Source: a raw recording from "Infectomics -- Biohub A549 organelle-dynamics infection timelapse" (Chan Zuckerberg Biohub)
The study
Live A549 human lung adenocarcinoma cells carrying fluorescent reporters are filmed in 3D on Mantis, a combined label-free and light-sheet microscope, either uninfected or infected with dengue or Zika virus (MOI 5), with 81 fields per condition.

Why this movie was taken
It is one field of the uninfected control, well B2 (no virus or vehicle added), part of a collection for comparing cells with and without infection; nobody chose it for what it shows. Left panel: fluorescence, green = CAAX-mScarlet (plasma membrane), magenta = H2B-IFP (nucleus). Right panel: label-free phase of the same field, one plane. No channel reports infection. There are 11 frames, 120 min apart, from 5 h to 25 h after the other wells were infected (taking the archive's hours post perturbation as the first frame). 0.260 µm per pixel. The fluorescence is a projection that may not span the cells' whole depth, shown with gamma 0.7 and fixed contrast; the brightest parts can saturate. Bleaching, drift and focus are not corrected. Fields of one well can overlap, so they are not independent replicates.

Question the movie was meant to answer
How do the shape, position, membrane and nuclei of uninfected cells behave over these 20 h, as a reference for the infected wells?

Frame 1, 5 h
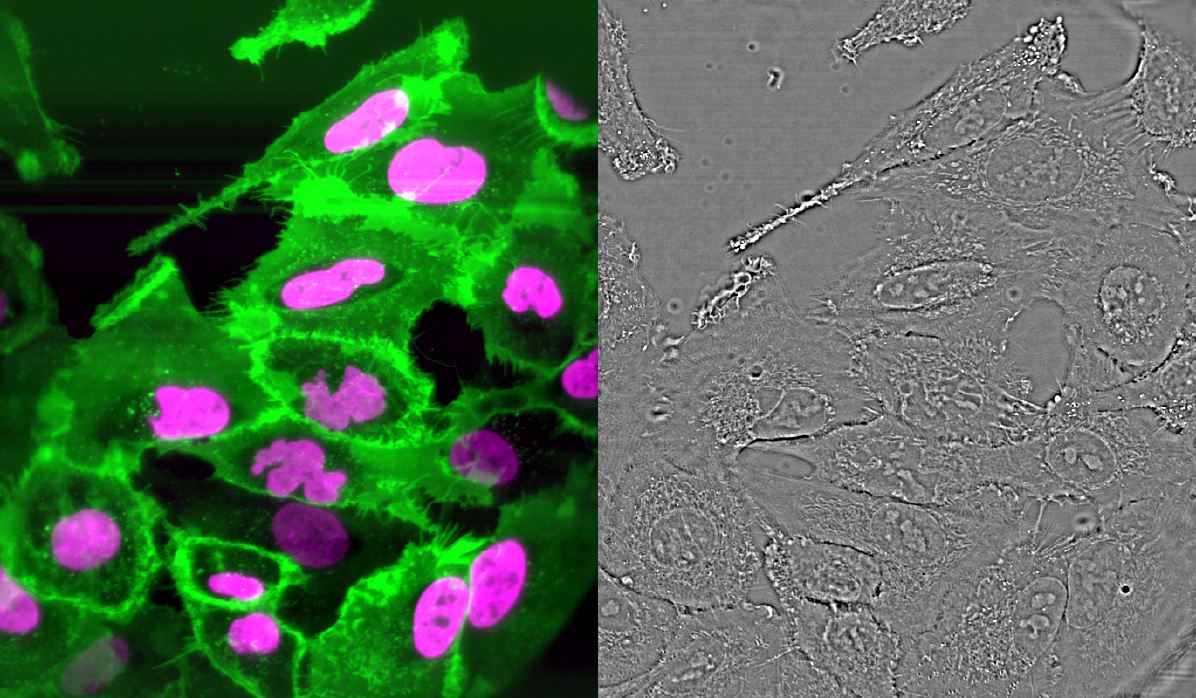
These are A549 cells, an alveolar-type lung adenocarcinoma line that grows as an adherent, loosely joined epithelium whose cells spread, crawl and divide. CAAX-mScarlet is held in the plasma membrane by a lipid anchor, so it outlines edges, protrusions and some internal membrane. H2B-IFP is built into nucleosomes and reports chromatin shape and, when cells divide, chromosome condensation. With no virus added, the next 20 h should show how much movement, division and nuclear irregularity these cells produce on their own, the baseline for judging dengue or Zika effects.

At 5 h the cells form a well-spread but incomplete sheet, with open substrate along one side and a gap inside it. Fine filopodia or retraction fibres fringe many margins. The elongated cell at the free edge trails a long, spiky process, probably a tail still adhering after the body moved, though one frame cannot give direction. Neighbours overlap or interdigitate where membrane signal is strong.

Most nuclei are smooth ovals with nucleoli visible in phase, so they are in interphase. Two adjacent cells have deeply lobed nuclei, probably malformed interphase nuclei rather than early mitosis; later frames can test this. Another nucleus is indented beside CAAX-positive puncta, probably clustered endosomal or Golgi membrane. Reporter levels vary between cells even without infection.

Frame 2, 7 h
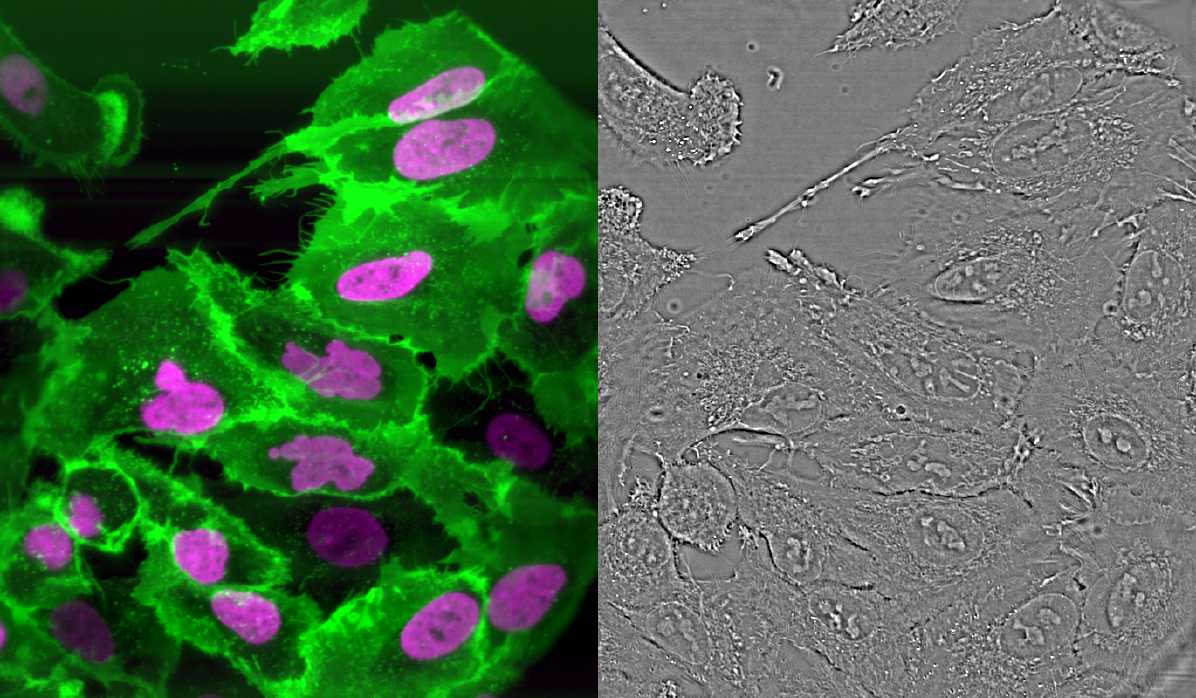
The sheet is rearranging by crawling and spreading, and one cell has probably divided. The free-edge cell's body and nucleus have moved away while its tail tip stayed in place and the process thinned, confirming that this is a trailing tail still anchored to the substrate. Neighbours have spread over most of the internal gap, leaving small holes. The cell above it shifted toward the gap, trailing fine fibres on the free side.

At the lower left, one large spread cell with a single nucleus is replaced by two adjacent smaller nuclei, one in a compact, rounded cell. This is probably a division completed between frames, though a cell moving in is not excluded. The paired small cells nearby have flattened and their nuclei enlarged, as re-spreading daughters would.

Both lobed nuclei remain lobed and uncondensed after 2 h, which argues against mitosis. CAAX-positive lines crossing one may be membrane in nuclear folds or lying over it. The indented nucleus now bears a distinct bud, so nuclear shape remodels without virus.

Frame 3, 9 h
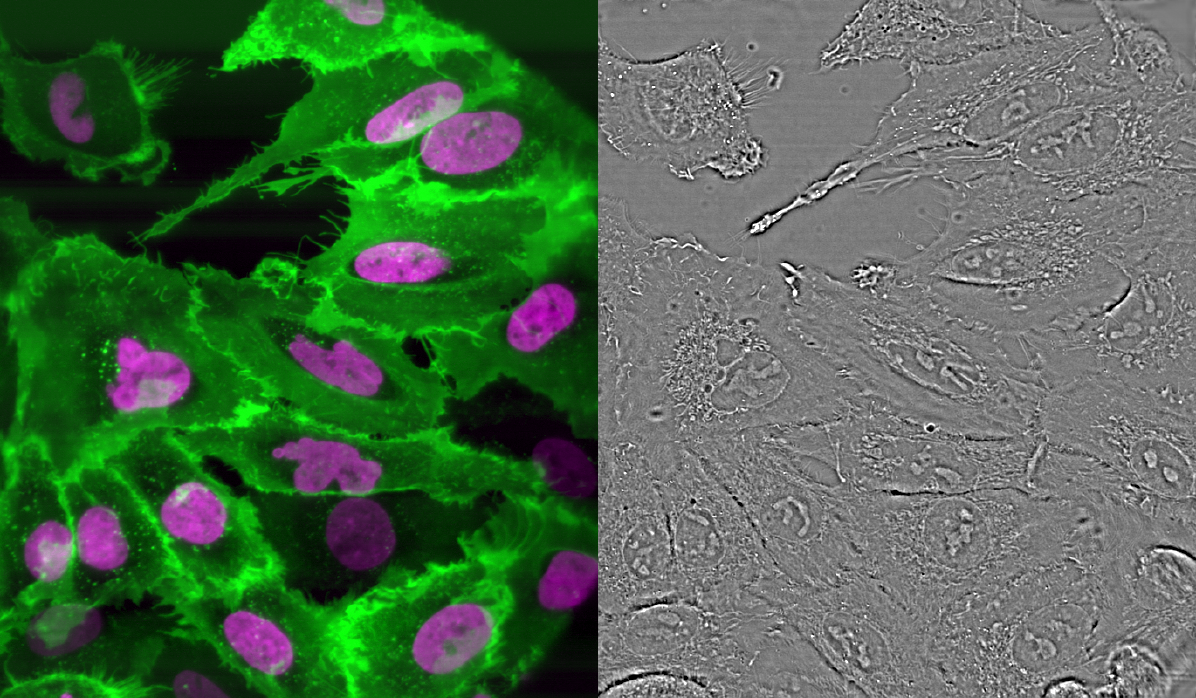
The pair at the lower left is now behaving like two daughter cells after division: the rounded partner has flattened, a CAAX-positive border separates the two, and their nuclei are similar in size. This strengthens the earlier reading, although the division itself fell between frames. More cells have rounded at the lower edge of the field: one shows a thick phase rim, CAAX-positive retraction fibres and a compact bright fleck of H2B, and at least two sit at the lower right corner. They are probably mitotic, though the field edge cuts off most of their chromatin.

The large cell with the budded nucleus has spread along the free edge, closing the small opening beside it. Its nucleus has become more lobed around the notch where CAAX puncta and phase-dense granules gather, probably endosomal or Golgi membrane near the centrosome. Of the two malformed nuclei, the upper has become narrower and longer as its cell stretched and has lost the membrane lines crossing it, but it keeps marginal lobes; the lower keeps its lobes and small bleb. Cell stretching therefore changes such a nucleus without smoothing it out.

The isolated cell has advanced, its nucleus following the ruffling lobe into open space. The tailed cell has stopped moving away: the tip stays anchored and the process looks beaded in phase, but the nucleus has come back about 7 µm toward it, so the tail is no longer being stretched.

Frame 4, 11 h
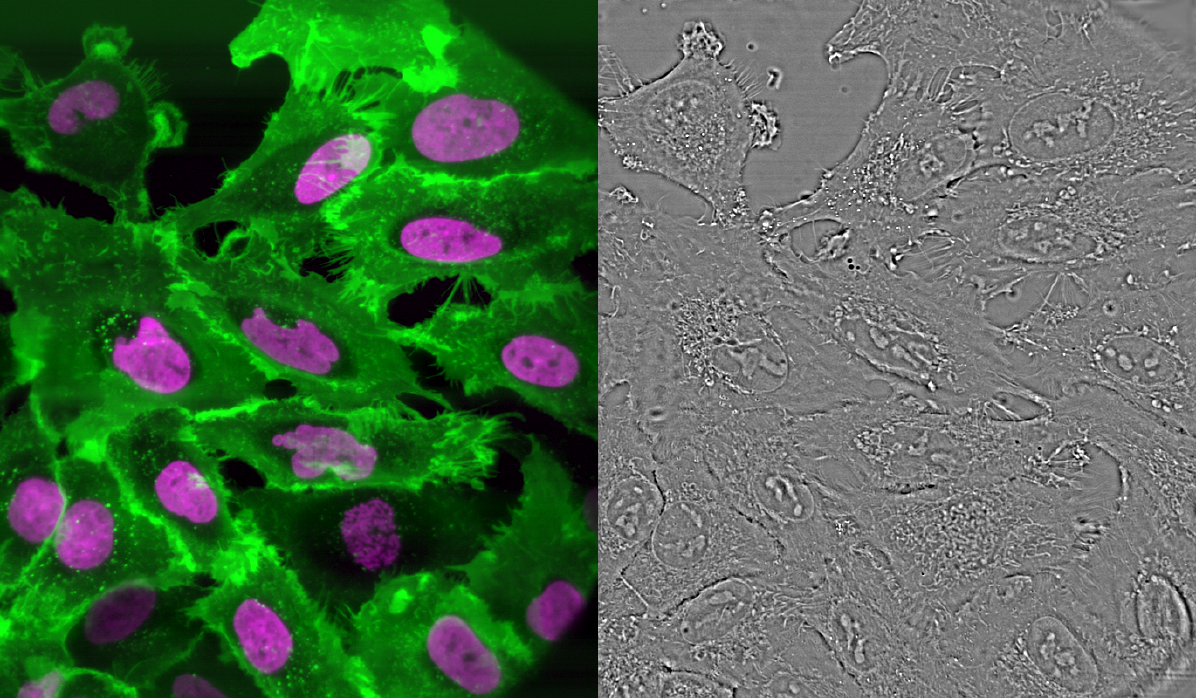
One cell in the lower centre has begun mitosis. At 9 h its H2B signal was smooth and nucleoli were visible; now its chromatin is resolved into many condensed threads and clumps, and in phase the nucleoli have been lost in a granular texture. This is late prophase, with condensin compacting the chromosomes and rRNA synthesis shutting down. The cell has not yet rounded. An overlapping field imaged at the same time point shows this cell with its chromosomes in a prometaphase ring and with retraction fibres at its margin, so it is passing through these stages quickly. Unlike this nucleus, the lobed ones still show no condensation.

The tailed cell has now clearly reversed: its nucleus has moved about 26 µm back along the process toward the anchored tip in 2 h, and the process has widened into a broad sheet. The anchored tail probably became a new front, its adhesions already in place. The isolated cell, ruffling at two other corners, now meets the sheet edge near that tip, shrinking the open space.

Elsewhere, neighbours pulled apart, opening gaps spanned by fine retraction fibres. The upper malformed nucleus keeps its shallow notch facing CAAX puncta.

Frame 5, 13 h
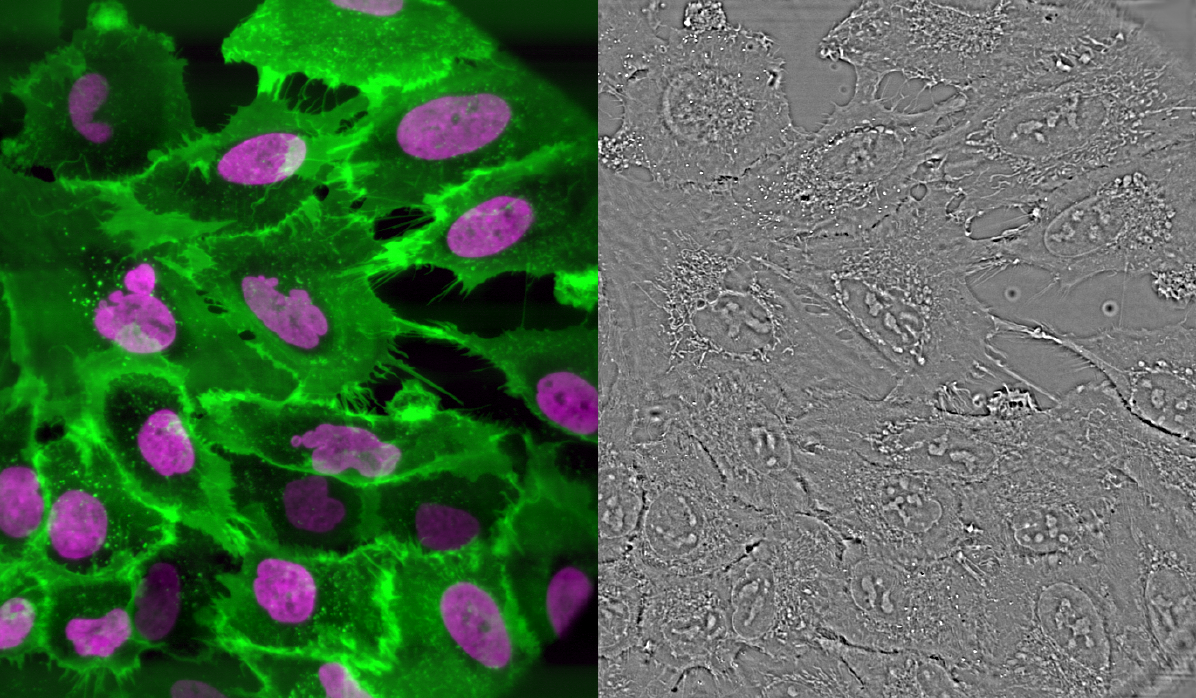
The cell in prophase at 11 h has divided and its daughters are already back in interphase. Two nuclei with the same weak H2B level now sit where it was, each smaller than most neighbouring nuclei, with nucleoli re-formed in phase and CAAX-positive membrane between the cells. Together they hold about as much H2B as the prophase nucleus did. Metaphase, anaphase, cytokinesis and most re-spreading therefore fit within 2 h, which supports the prophase reading. One daughter nucleus is notched, so a fresh nucleus can be irregular without virus. Near the lower left edge, where a rounded cell stood at 9 h, two small, bright nuclei now lie in flat cells; they may be its daughters, though the field edge prevents tracking.

The bud on the indented nucleus has rounded up and is joined by only a narrow neck, still beside the CAAX puncta. Local lamina weakness or pulling from the centrosomal region could produce this; whether it separates is unknown. Both malformed nuclei stay lobed and uncondensed.

The formerly tailed cell has kept moving back and joined the isolated cell, narrowing the open space. At the right, a neighbour has moved away, enlarging a gap crossed by membrane tethers, so the sheet closes in one place while it opens in another.

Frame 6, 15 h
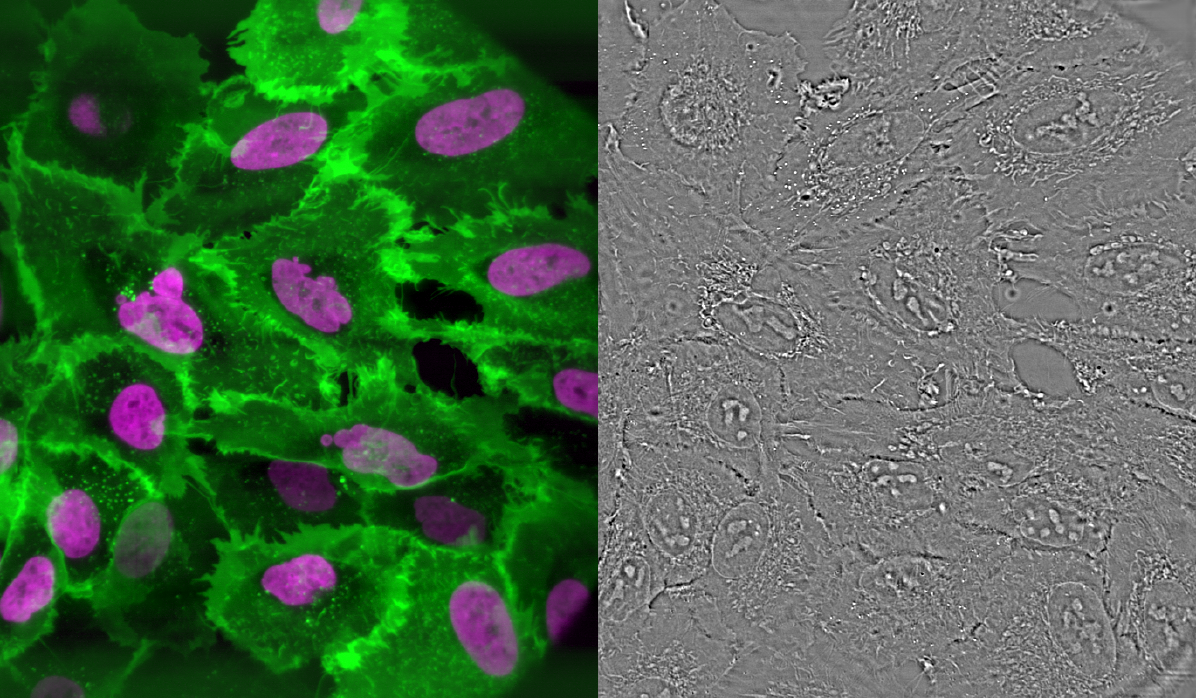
The sheet is closing its gaps by spreading from several sides. The wide opening beside the notched-nucleus cell has shrunk to two smooth-edged holes, from about 850 µm² in all at 13 h to about 300 µm²: the neighbour whose nucleus shifted toward it has broadened, and the thin process spanning it has become a wide membrane bridge between the holes. Actin-driven lamellipodia probably widened along these existing contacts. The retraction-fibre gap below the bright cell at the upper edge has also filled, as that cell moved inward.

The bud remains attached on a broader base, with small lobes beside the CAAX puncta, so the narrow neck did not lead to separation. Both malformed nuclei stay lobed and uncondensed. By contrast, the notched daughter nucleus has become a smoother oval, so its early irregularity was short-lived.

In the isolated cell the area of nuclear H2B signal has fallen by about half in 2 h and its inner edge is blurred, while phase shows no matching loss of the nucleus. The projection probably no longer spans this nucleus's full depth, so its curved outline is not evidence of nuclear bending or chromatin loss.

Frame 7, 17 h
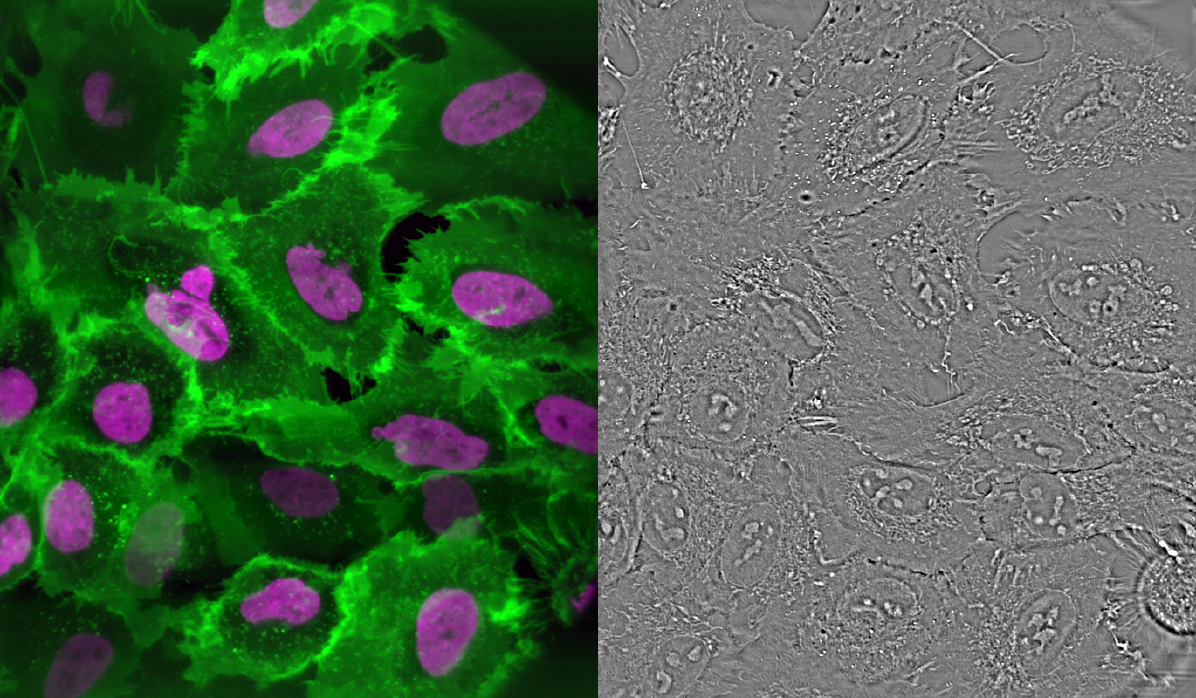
Another cell, at the lower right edge of the field, has entered mitosis. At 15 h it was flat; now phase shows a thick, rounded body with a bright rim, and CAAX-positive retraction fibres radiate to where its margin had been. Mitotic cells round by dismantling focal adhesions, staying loosely held by retraction fibres, while cortical actomyosin tension and intracellular pressure rise (PMC7423972). The field edge cuts off most of its chromatin, but the visible part is a jagged, condensed piece, and an overlapping field shows the whole as one compact, irregular chromosome mass, not the scattered fragments of apoptosis.

The sheet has remodelled its gaps rather than simply sealing them. The lower hole has largely filled, while the neighbour on its far side moved toward the notched-nucleus cell and the upper hole became a crescent of little smaller area. That neighbour's margin bears many filopodia or retraction fibres, whereas the facing edge is smooth. Another gap has opened below the notched-nucleus cell.

The bud has a narrow neck again, so its connection widens and narrows without separating. The lower malformed nucleus has travelled with its cell, keeping its bleb, so this irregularity is compatible with migration.

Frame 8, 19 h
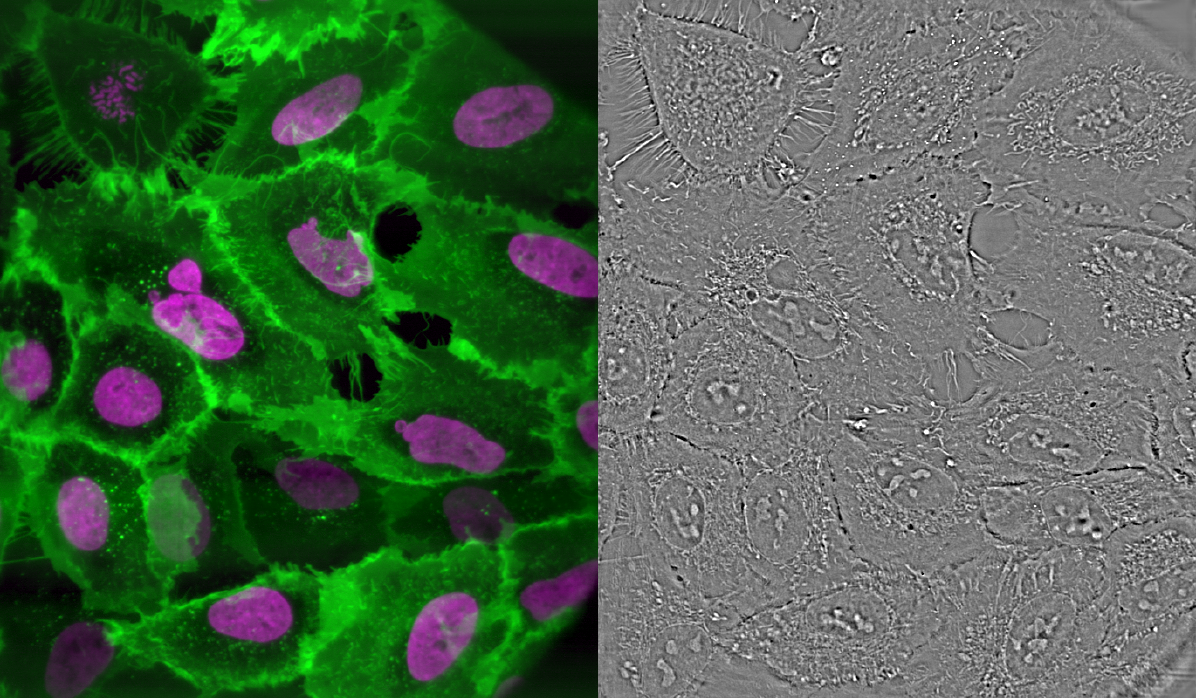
The isolated cell that joined the sheet has entered mitosis. Its H2B signal is now a loose cluster of separate condensed pieces, and phase shows no nuclear outline or nucleoli, so it is probably in prometaphase, after nuclear envelope breakdown and before chromosome alignment. Its body has drawn in, leaving dense CAAX-positive retraction fibres reaching to its former margin; these probably keep it anchored and can guide re-spreading. Thin CAAX-positive filaments also curve over its upper surface and over nuclei of cells that are not dividing.

At the lower right edge, a flat cell with nucleoli now occupies the place of the rounded one. Only one likely daughter is clearly in view, but an overlapping field shows a second interphase nucleus across a CAAX-positive border, so the division was completed within 2 h.

The notched nucleus has a wider concavity facing a CAAX-positive network. This may be endosomal or Golgi membrane near the centrosome, so mechanical indentation is plausible, but some filaments run on to the cell edge beside the gap and may be surface fibres. The neighbour's nucleus has moved away; the crescent gap became rounder without shrinking (about 105 µm²), while two gaps below enlarged, the lowest spanned by fibres. The bud now looks almost detached, but a thin connection cannot be excluded.

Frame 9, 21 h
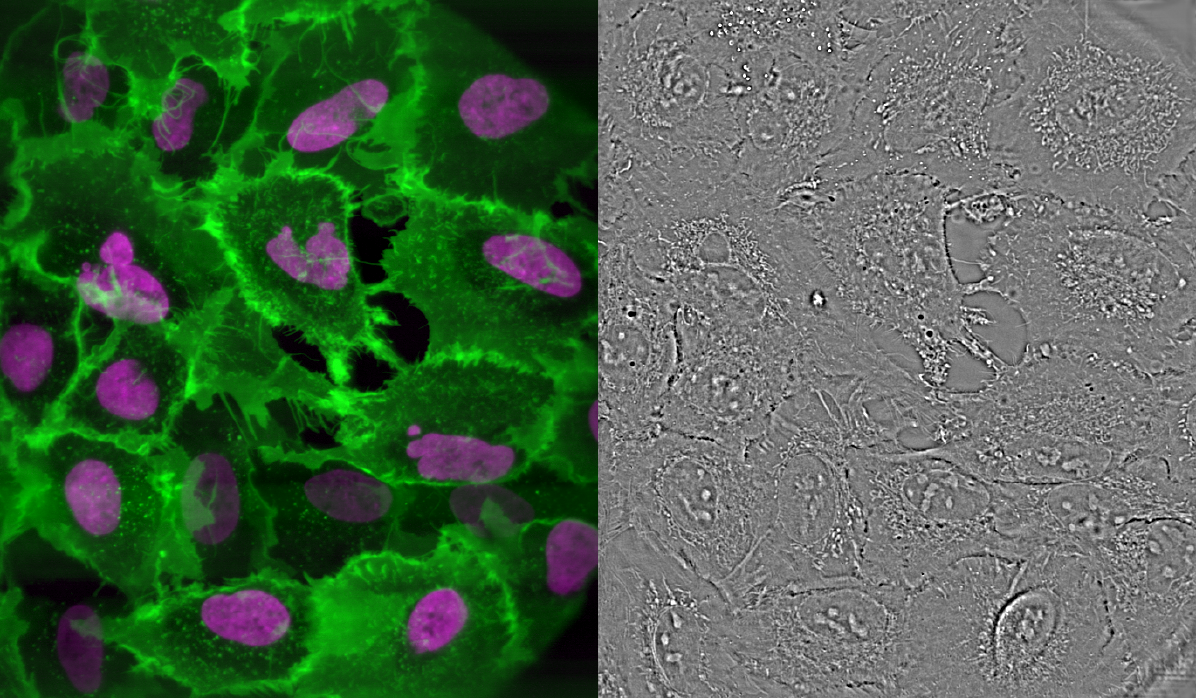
The isolated cell has finished the division it was in at 19 h: its loose chromosome cluster is replaced by two nuclei with similarly weak H2B, nucleoli re-formed in phase, and a CAAX-positive border between them. This supports the prometaphase reading. The daughters have already spread over the space once crossed by retraction fibres, closing that opening. Long CAAX-positive filaments loop over their nuclei, many rooted in the bright contact zones with neighbours. Similar filaments lie over nearby cells that have not divided, so they may be neighbours' protrusions or dorsal folds as readily as leftover retraction fibres. One daughter nucleus is waisted soon after division.

The notched-nucleus cell has contracted, its margins drawing in and opening gaps along its right and lower sides (from about 260 to 390 µm² in all), while bright tapered attachments still tether it to its neighbours. Its nucleus has become U-shaped with lobed ends, so perinuclear pulling or compression may have changed with cell tension; its chromatin is uncondensed, so this is not evident mitotic entry.

The bud is broadly in contact with its nucleus, so it probably never detached. At the lower right, one cell has a smaller nucleus with a strong phase rim, suggesting local thickening, but its nucleoli persist.

